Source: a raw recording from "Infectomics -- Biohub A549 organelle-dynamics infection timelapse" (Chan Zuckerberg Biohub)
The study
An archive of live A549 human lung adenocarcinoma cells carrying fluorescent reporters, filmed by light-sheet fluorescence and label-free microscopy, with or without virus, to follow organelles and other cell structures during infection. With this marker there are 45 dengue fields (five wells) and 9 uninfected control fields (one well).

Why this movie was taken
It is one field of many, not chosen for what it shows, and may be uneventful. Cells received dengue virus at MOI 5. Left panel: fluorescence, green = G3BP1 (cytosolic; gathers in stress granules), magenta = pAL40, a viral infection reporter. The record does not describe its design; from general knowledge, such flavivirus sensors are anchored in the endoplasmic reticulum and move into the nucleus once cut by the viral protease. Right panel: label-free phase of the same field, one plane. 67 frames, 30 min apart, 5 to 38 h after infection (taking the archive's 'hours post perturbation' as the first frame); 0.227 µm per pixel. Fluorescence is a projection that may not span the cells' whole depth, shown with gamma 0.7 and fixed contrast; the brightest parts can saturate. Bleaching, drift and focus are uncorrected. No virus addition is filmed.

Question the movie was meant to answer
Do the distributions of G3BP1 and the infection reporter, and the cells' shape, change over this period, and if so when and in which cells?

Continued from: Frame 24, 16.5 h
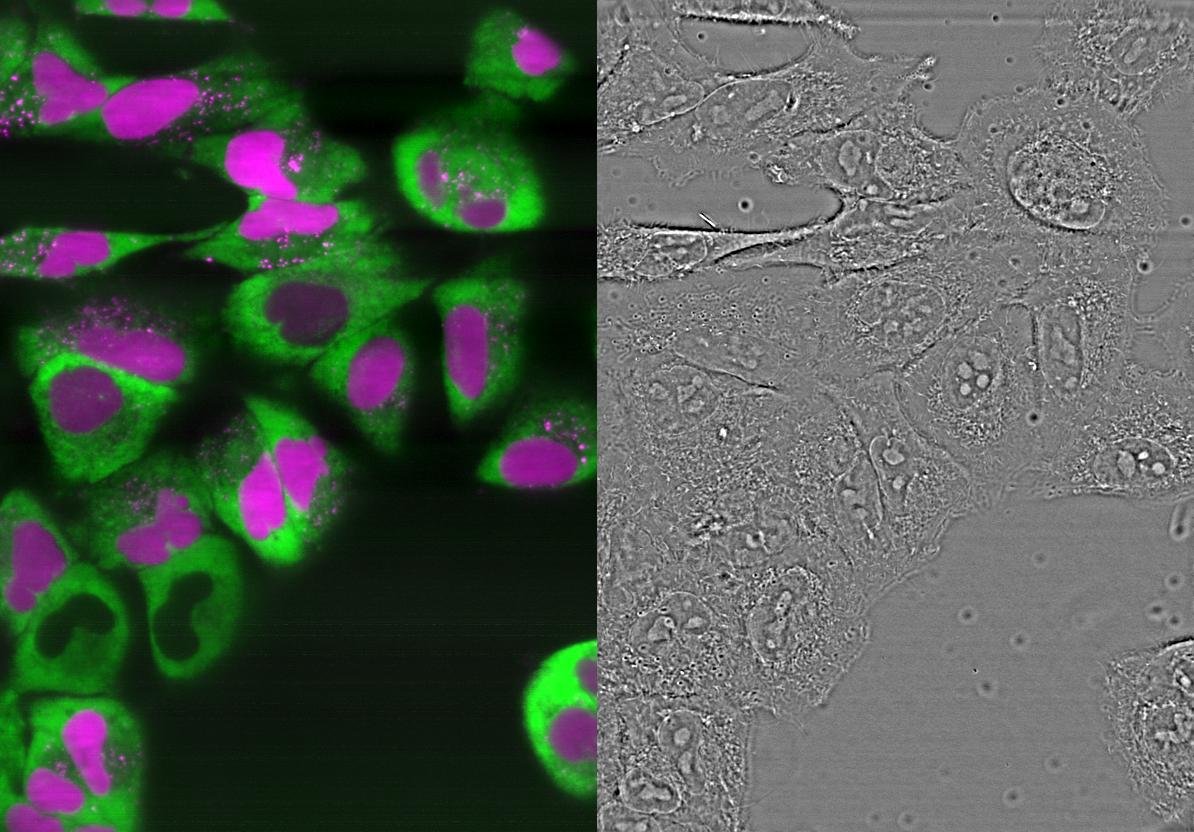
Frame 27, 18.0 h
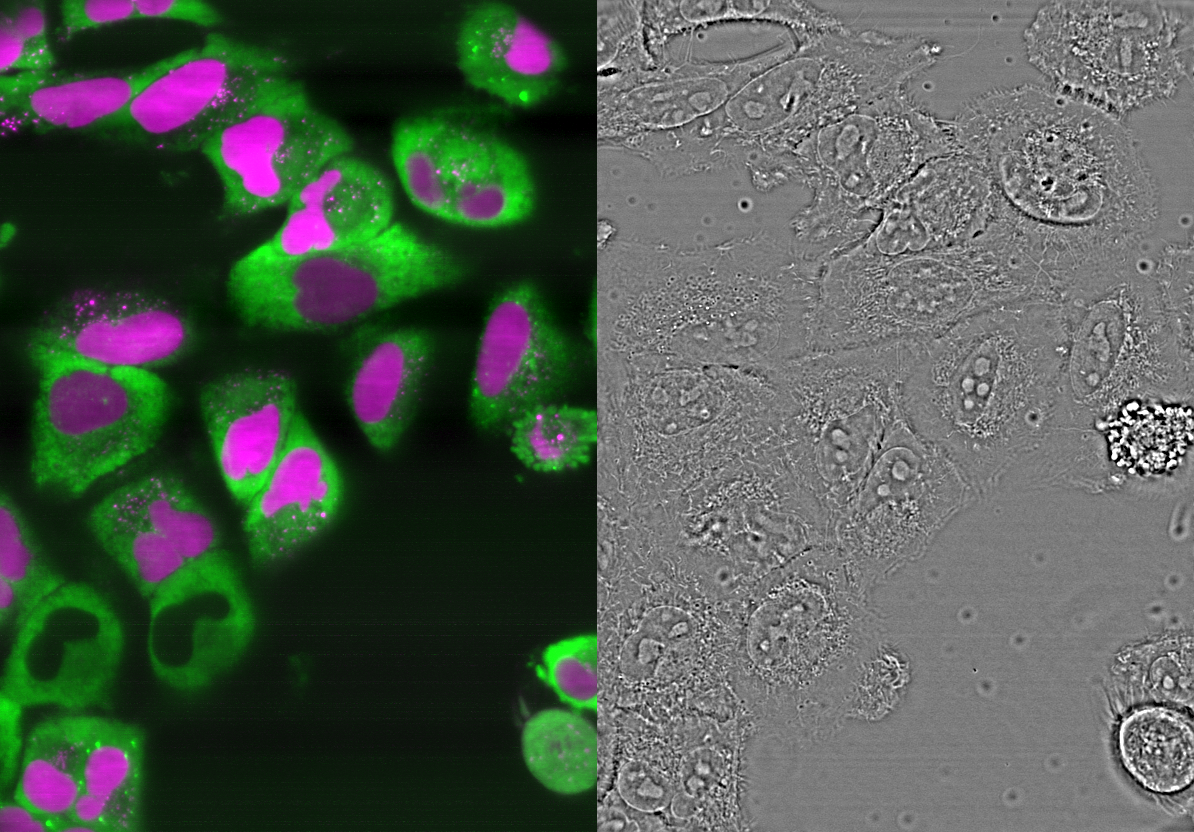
The isolated right-hand cell, which carried G3BP1 foci at 14.0-15.5 h and then cleared them, now probably begins to die: it is still flat with a pAL40-filled nucleus at 17.5 h, but by 18.0 h it has collapsed into a cluster of blebs and its compact nuclear signal is lost. Violent actomyosin blebbing fits apoptosis. The cell had therefore recovered from its granule episode for about two hours, so foci did not lead directly into death, and whether the virus killed it is unknown. The lower-right sphere beside the bright G3BP1-rich cell has mixed G3BP1 and pAL40 without nuclear outlines, so mitosis is likelier there than death.

The strand between the spindle cell's daughters breaks by 17.5 h as the left one leaves view, without settling whether it was a bridge or tail. The remaining daughter rounds up, and its nucleus is squeezed aside by a puncta-bearing centre, perhaps crowded ER or endolysosomes.

The broad G3BP1-rich cell keeps accumulating nuclear pAL40; the puncta-poor pair stays dark. Small G3BP1 foci appear in the lower-left cell from 17.5 h. In the top-right cell G3BP1 is smooth at 17.5 h and by 18.0 h forms discrete foci on both sides of the nucleus, away from pAL40 puncta; they are likely stress granules, with edge contraction explaining at most the largest one at the margin.

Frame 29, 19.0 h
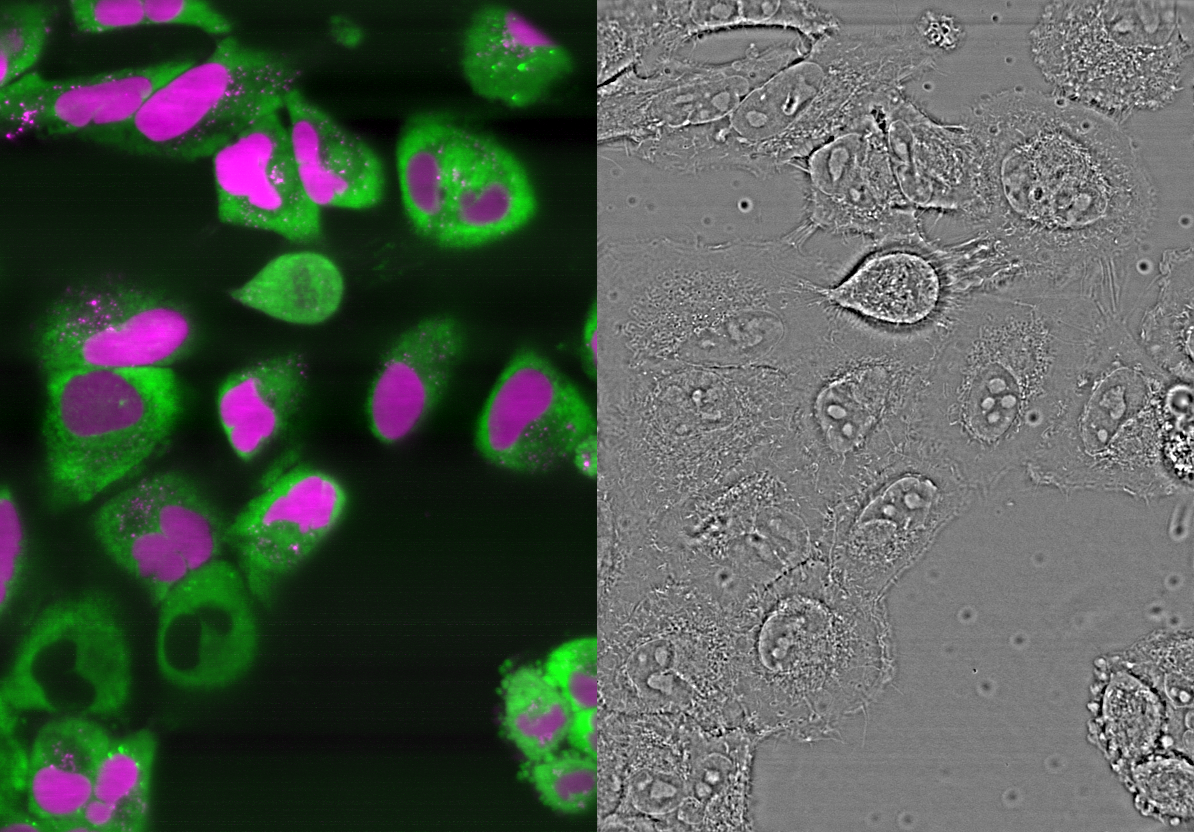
The broad G3BP1-rich cell enters mitosis despite its rising reporter signal. It is flat at 18.5 h with an intact, rounder nucleus, and by 19.0 h it has drawn into a teardrop tethered by retraction fibres. Its pAL40 disperses and G3BP1 surrounds an irregular dark centre, as expected for condensed chromosomes after nuclear-envelope breakdown.

The lower-right sphere stays round to 18.5 h, then becomes two blebbing bodies with pAL40 concentrated in separate nuclei. This supports the mitosis reading: blebbing probably accompanies cytokinesis and early spreading, while soluble reporter re-enters the rebuilt nuclei.

The dying cell stays compact and blebbed as it slips out of view, favouring death over transient blebbing; its neighbour spreads toward it. The remaining spindle daughter flattens again, so its rounding was temporary, and the inner-margin daughters move apart.

The puncta-poor pair stays dark. G3BP1 foci become less prominent in the lower-left cell but some persist at the top right, without a general stress-granule response.

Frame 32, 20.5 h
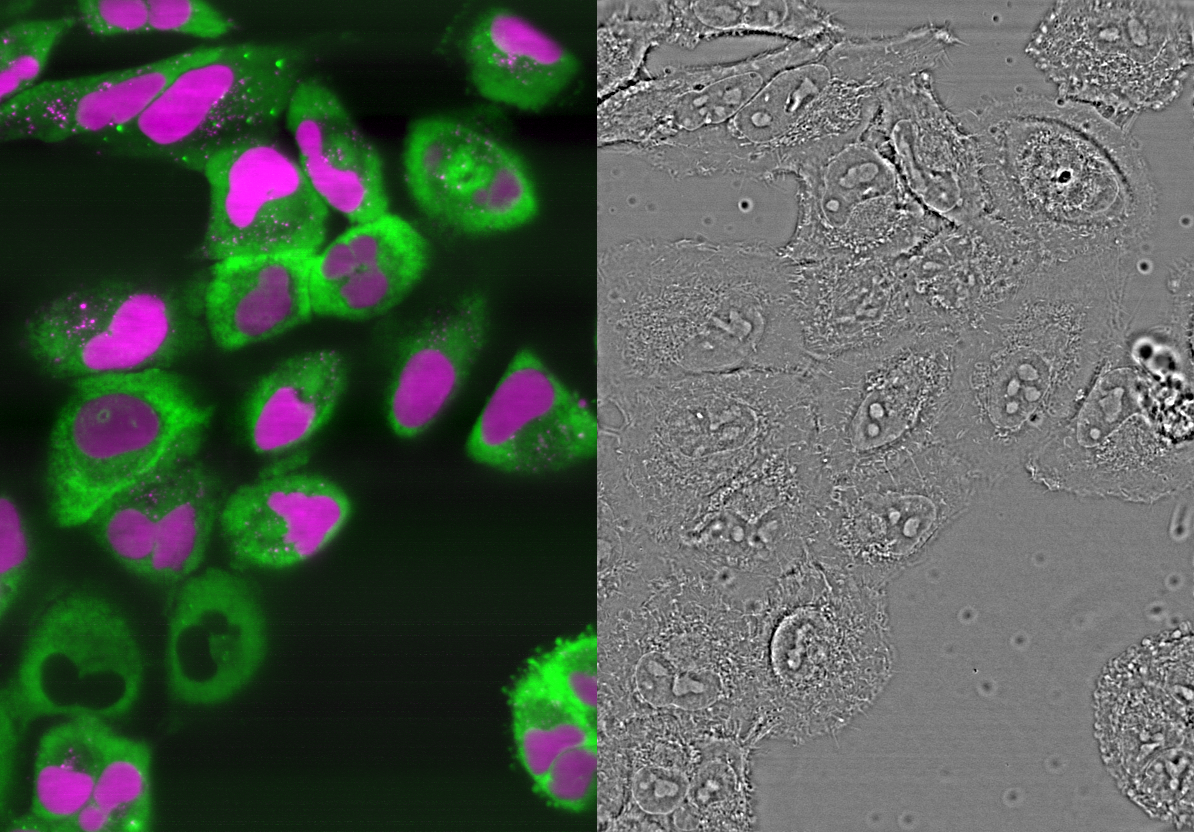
The broad G3BP1-rich cell finishes dividing, confirming mitosis: by 19.5 h its teardrop has become two cells with pAL40 already back in rebuilt nuclei. By 20.5 h both have flattened against each other and the cells above. The right daughter's nucleus grows deeply lobed, from either envelope folding or imperfect chromosome segregation. The lower-right daughters also flatten, though blebs persist along that cluster's edge.

In the round-nucleus cell on the left, a small G3BP1-rimmed ring persists within the nuclear area from 19.5 h, probably cytoplasm in an envelope invagination rather than a nuclear granule. The large upper-right cell gathers G3BP1 around its centre while its nuclear pAL40 fades, perhaps from thickening or early mitosis; loss of reporter is less certain.

The top-right cell's G3BP1 foci dwindle at 19.5-20.0 h and are almost gone by 20.5 h, a lifetime of about two hours. Reversal on this scale is expected of stress granules when translation resumes, so the fading supports that reading, although spreading may also lower their contrast. Small foci that mostly do not match pAL40 puncta persist from 19.5 h in the elongated upper-left cells, so granule-like condensation is now present in more than one place but still confined to a few cells. The puncta-poor pair stays dark.

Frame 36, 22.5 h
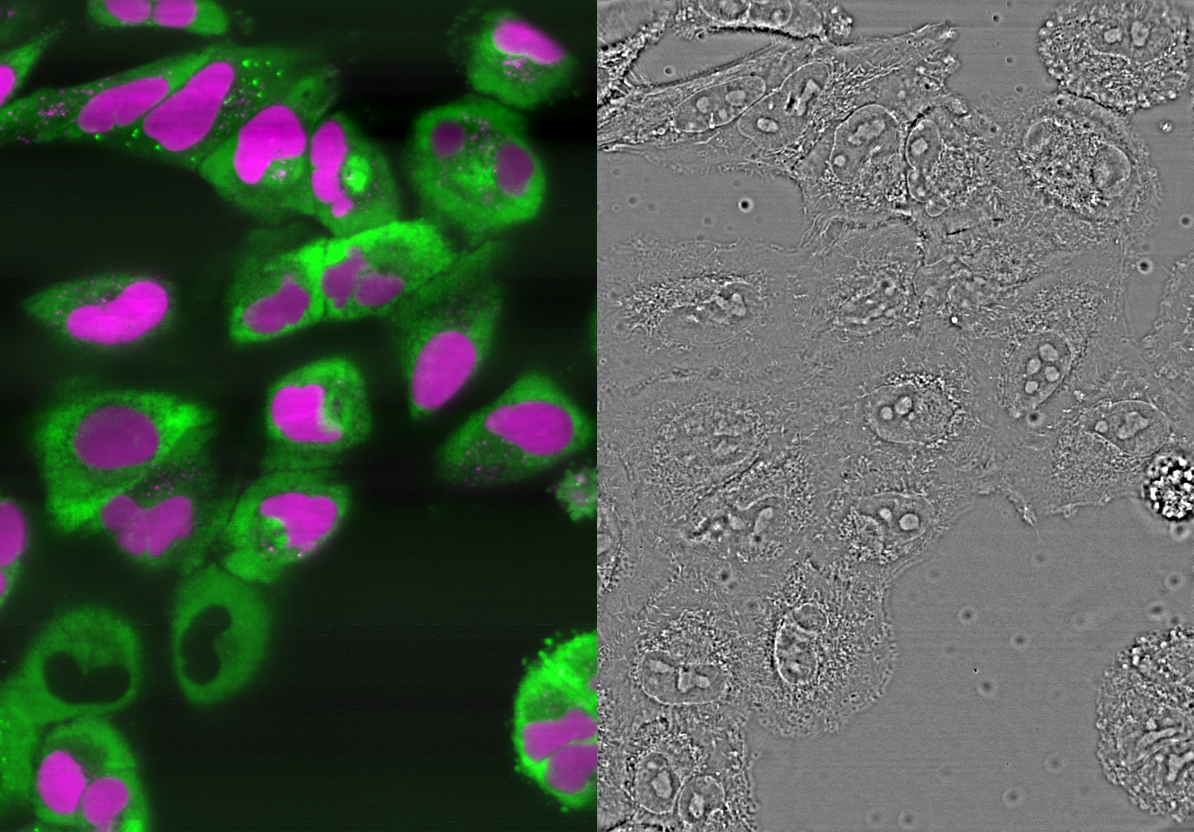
Several reporter-high cells are now building a G3BP1-containing compartment against the nucleus. In the narrow-nucleus cell at the upper middle, it first shows as a faint, speckled patch at 21.0 h and condenses by 22.5 h into a bright body lying in a nuclear concavity. Smaller pockets indent the nuclei of its left neighbour and both inner-margin daughters. Dengue remodels perinuclear ER into replication sites, and related viruses bend nuclei around them, so these may be viral factories; crowded endolysosomes, Golgi or thicker cytoplasm remain alternatives. The always-dark, puncta-poor pair also has curved nuclei, so nuclear shape alone is not diagnostic.

The large upper-right cell keeps separate, displaced nuclei around its centre, weakening my early-mitosis suggestion. The round-nucleus cell loses its nuclear ring, consistent with a transient envelope fold.

Compact G3BP1 foci persist in the elongated upper-left cells, strengthening the local stress-granule case. The dying cell's remnant returns at the right margin as a granular sphere, supporting death.

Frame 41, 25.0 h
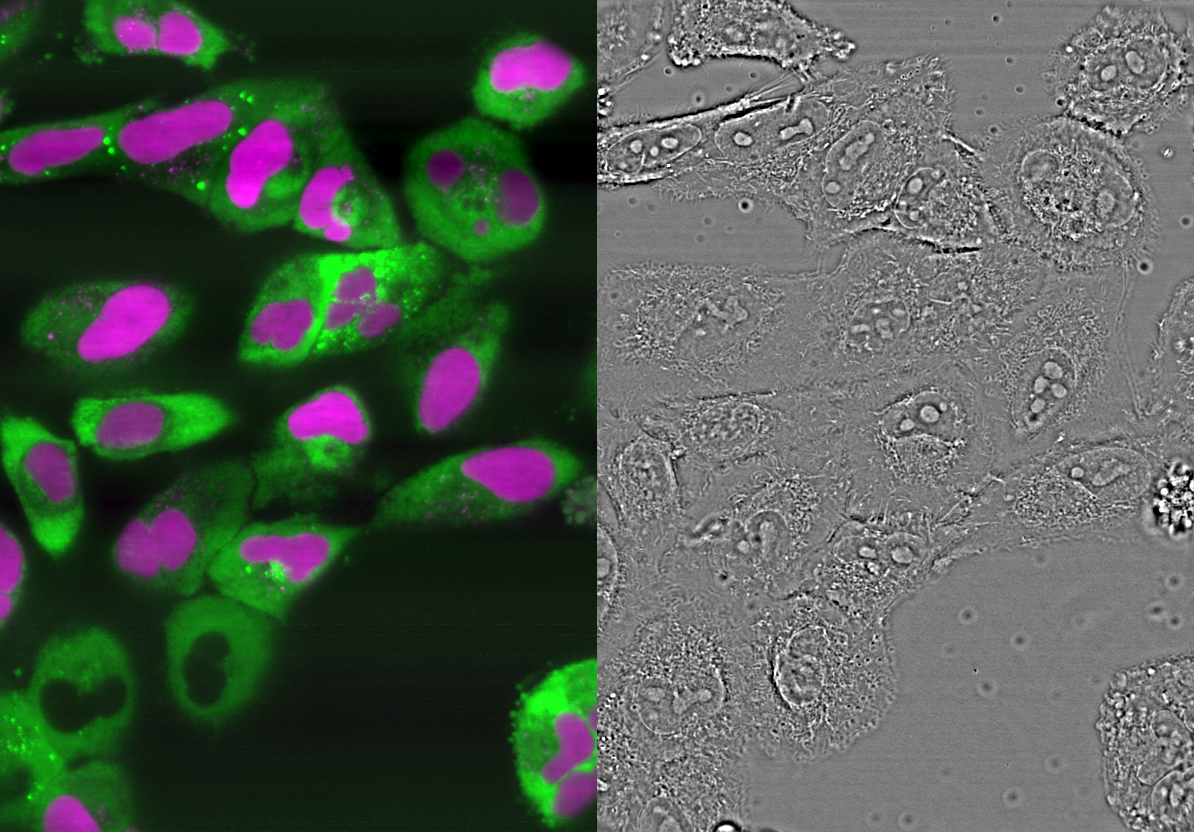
G3BP1 now condenses in several attached cells, the broadest stress-granule evidence so far. The right daughter of the broad G3BP1-rich cell keeps G3BP1 diffuse to 23.5 h, shows fine specks at 24.0 h and has many discrete foci through 24.5-25.0 h while still flat, so edge contraction is an unlikely cause. Its sister stays diffuse, so shared history does not set the timing. Foci also appear in the lower inner-margin daughter from 23.5 h, and those in the elongated upper-left cells look fewer and larger, perhaps fusing. At the lower-left edge they fill a different cell from the earlier one, with a nucleus that carries no visible pAL40, so foci do not require a positive reporter; that cell may be infected but lack the sensor. Stalled translation, through PKR or another stress kinase, is a likely but untested trigger. The puncta-poor pair stays dark and focus-free.

The narrow-nucleus cell's bright G3BP1 body loosens into a ring, though the nuclear concavity remains, so G3BP1 enrichment there is dynamic.

Division continues: the round-nucleus cell rounds around a dark chromosome-like band by 24.5 h, and two reporter-positive daughters have spread by 25.0 h. A cell at the bottom edge rounds at 24.0 h and blebs at 24.5 h, possibly dying.

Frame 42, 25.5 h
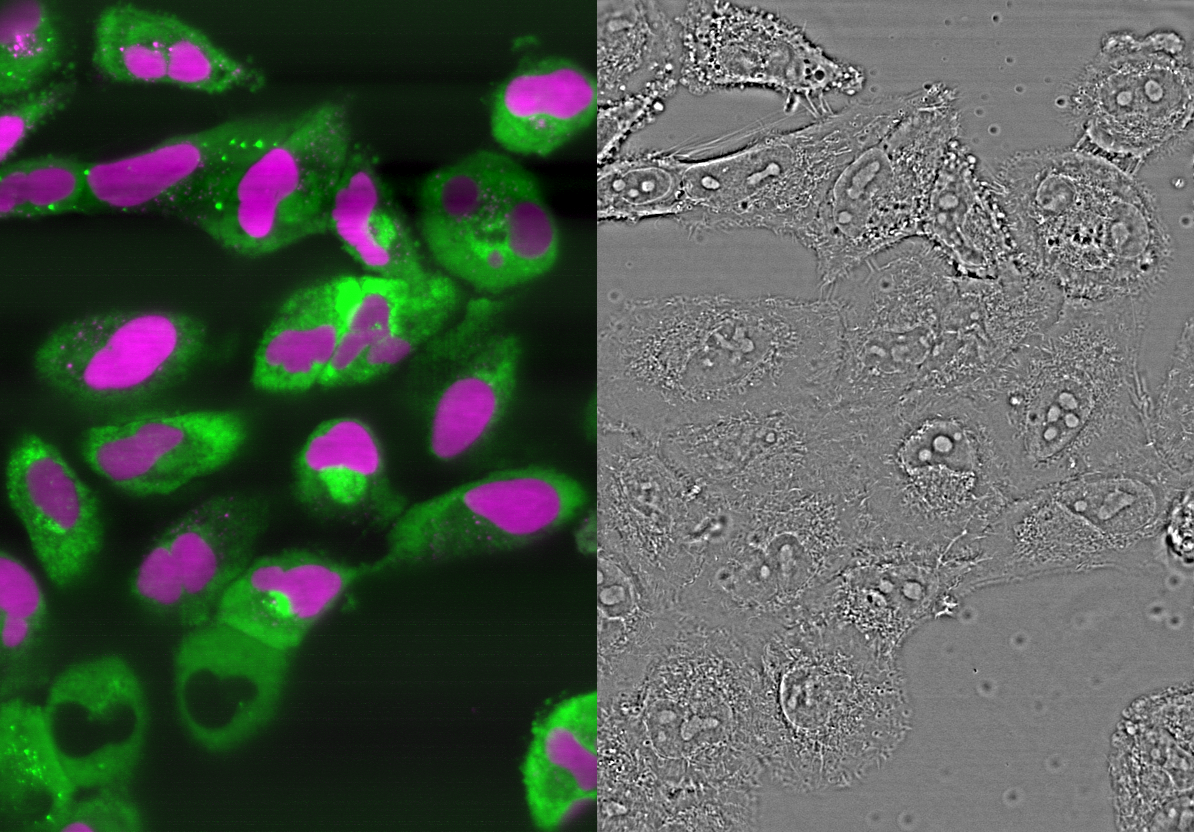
The right daughter of the broad G3BP1-rich cell dissolves most of its G3BP1 foci within 30 minutes. Its cytoplasm is mottled rather than dotted by 25.5 h, with G3BP1 still dense beside the nucleus and along the border with its sister. Such rapid reversal fits stress granules, which disassemble when translation restarts; in hepatitis C virus-infected cells they cycle on and off. Viral suppression is another possibility, and one loss does not establish cycling. Foci persist in the elongated upper-left cells and at the lower left, so timing is set cell by cell. The puncta-poor pair stays dark and focus-free.

Perinuclear G3BP1 rebuilds elsewhere: the upper inner-margin daughter's loose ring becomes a bright body filling the nuclear concavity, and the narrow-nucleus cell's becomes more compact. Both cells also contract, so thickening probably contributes and new recruitment to a viral compartment is not proven. In the lower inner-margin daughter, G3BP1 now lies in a patch at the nuclear notch, making its earlier foci weaker stress-granule candidates.

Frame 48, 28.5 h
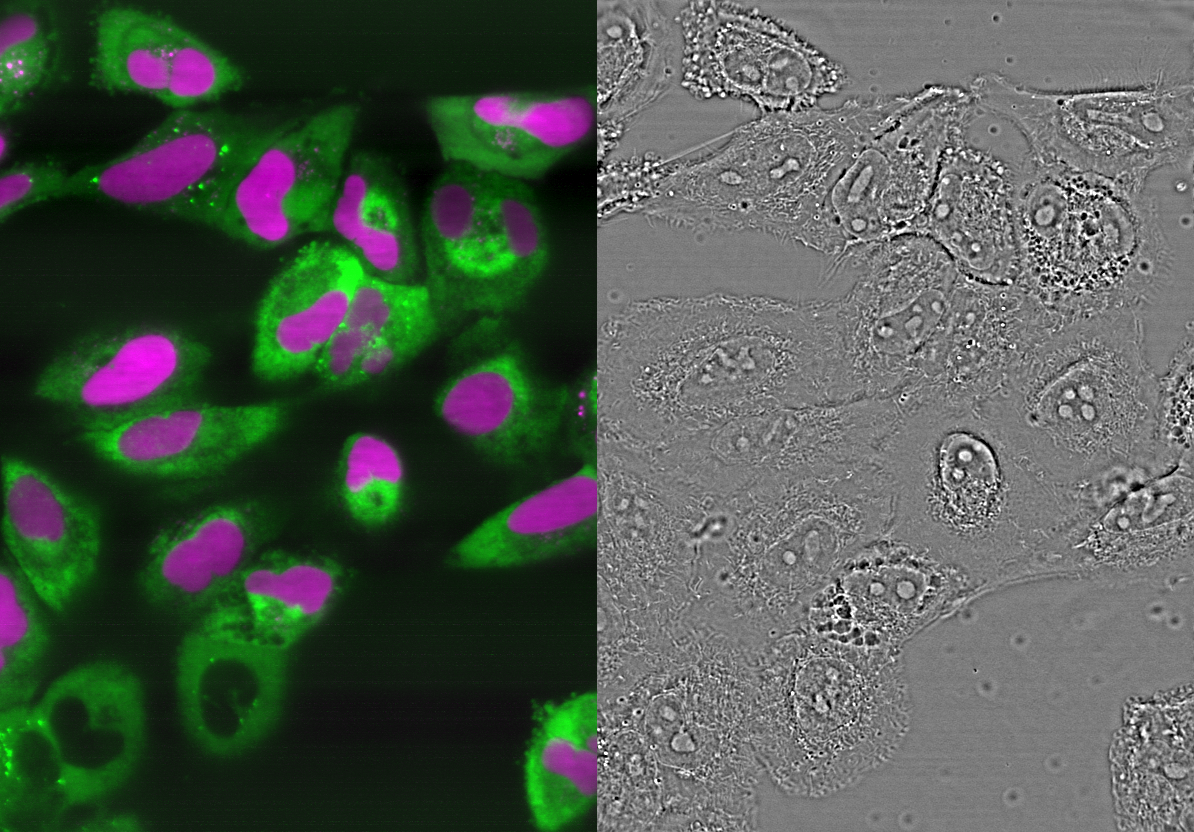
Several infected-culture cells now fill with vacuoles, a new response. The narrow-nucleus cell's left neighbour swells with large compartments around its nucleus from 26.0 to 27.5 h, then clears most of them by 28.5 h. The binucleate top cell does so near 27.0 h, and the lower inner-margin daughter and large upper-right cell by 28.0-28.5 h. G3BP1-free holes in some show that these are membrane-bound spaces excluding cytosol. Swollen endolysosomes or macropinosomes fit the reversal; dilated ER, reported in Zika infection, is possible.

In the upper inner-margin daughter, G3BP1 sharpens into a cap against the nucleus by 26.0-27.0 h, then hollows into a ring; the narrow-nucleus cell keeps a similar ring. Both probably surround a cytosol-excluding perinuclear compartment, its viral nature unproven.

The broad cell's right daughter cycles: it carries a few bright foci at 26.5-27.5 h, loses most by 28.0 h and has many again at 28.5 h. Granules therefore dissolve and re-form more than once in one cell, which strengthens the case for translation stalling and restarting. Upper-left foci persist. The focus-bearing cell at the lower-left edge has a nucleus no brighter in pAL40 than the empty background, and one puncta-poor cell, equally dark, now shows G3BP1 specks around its nucleus, so foci do not require detectable reporter activity.

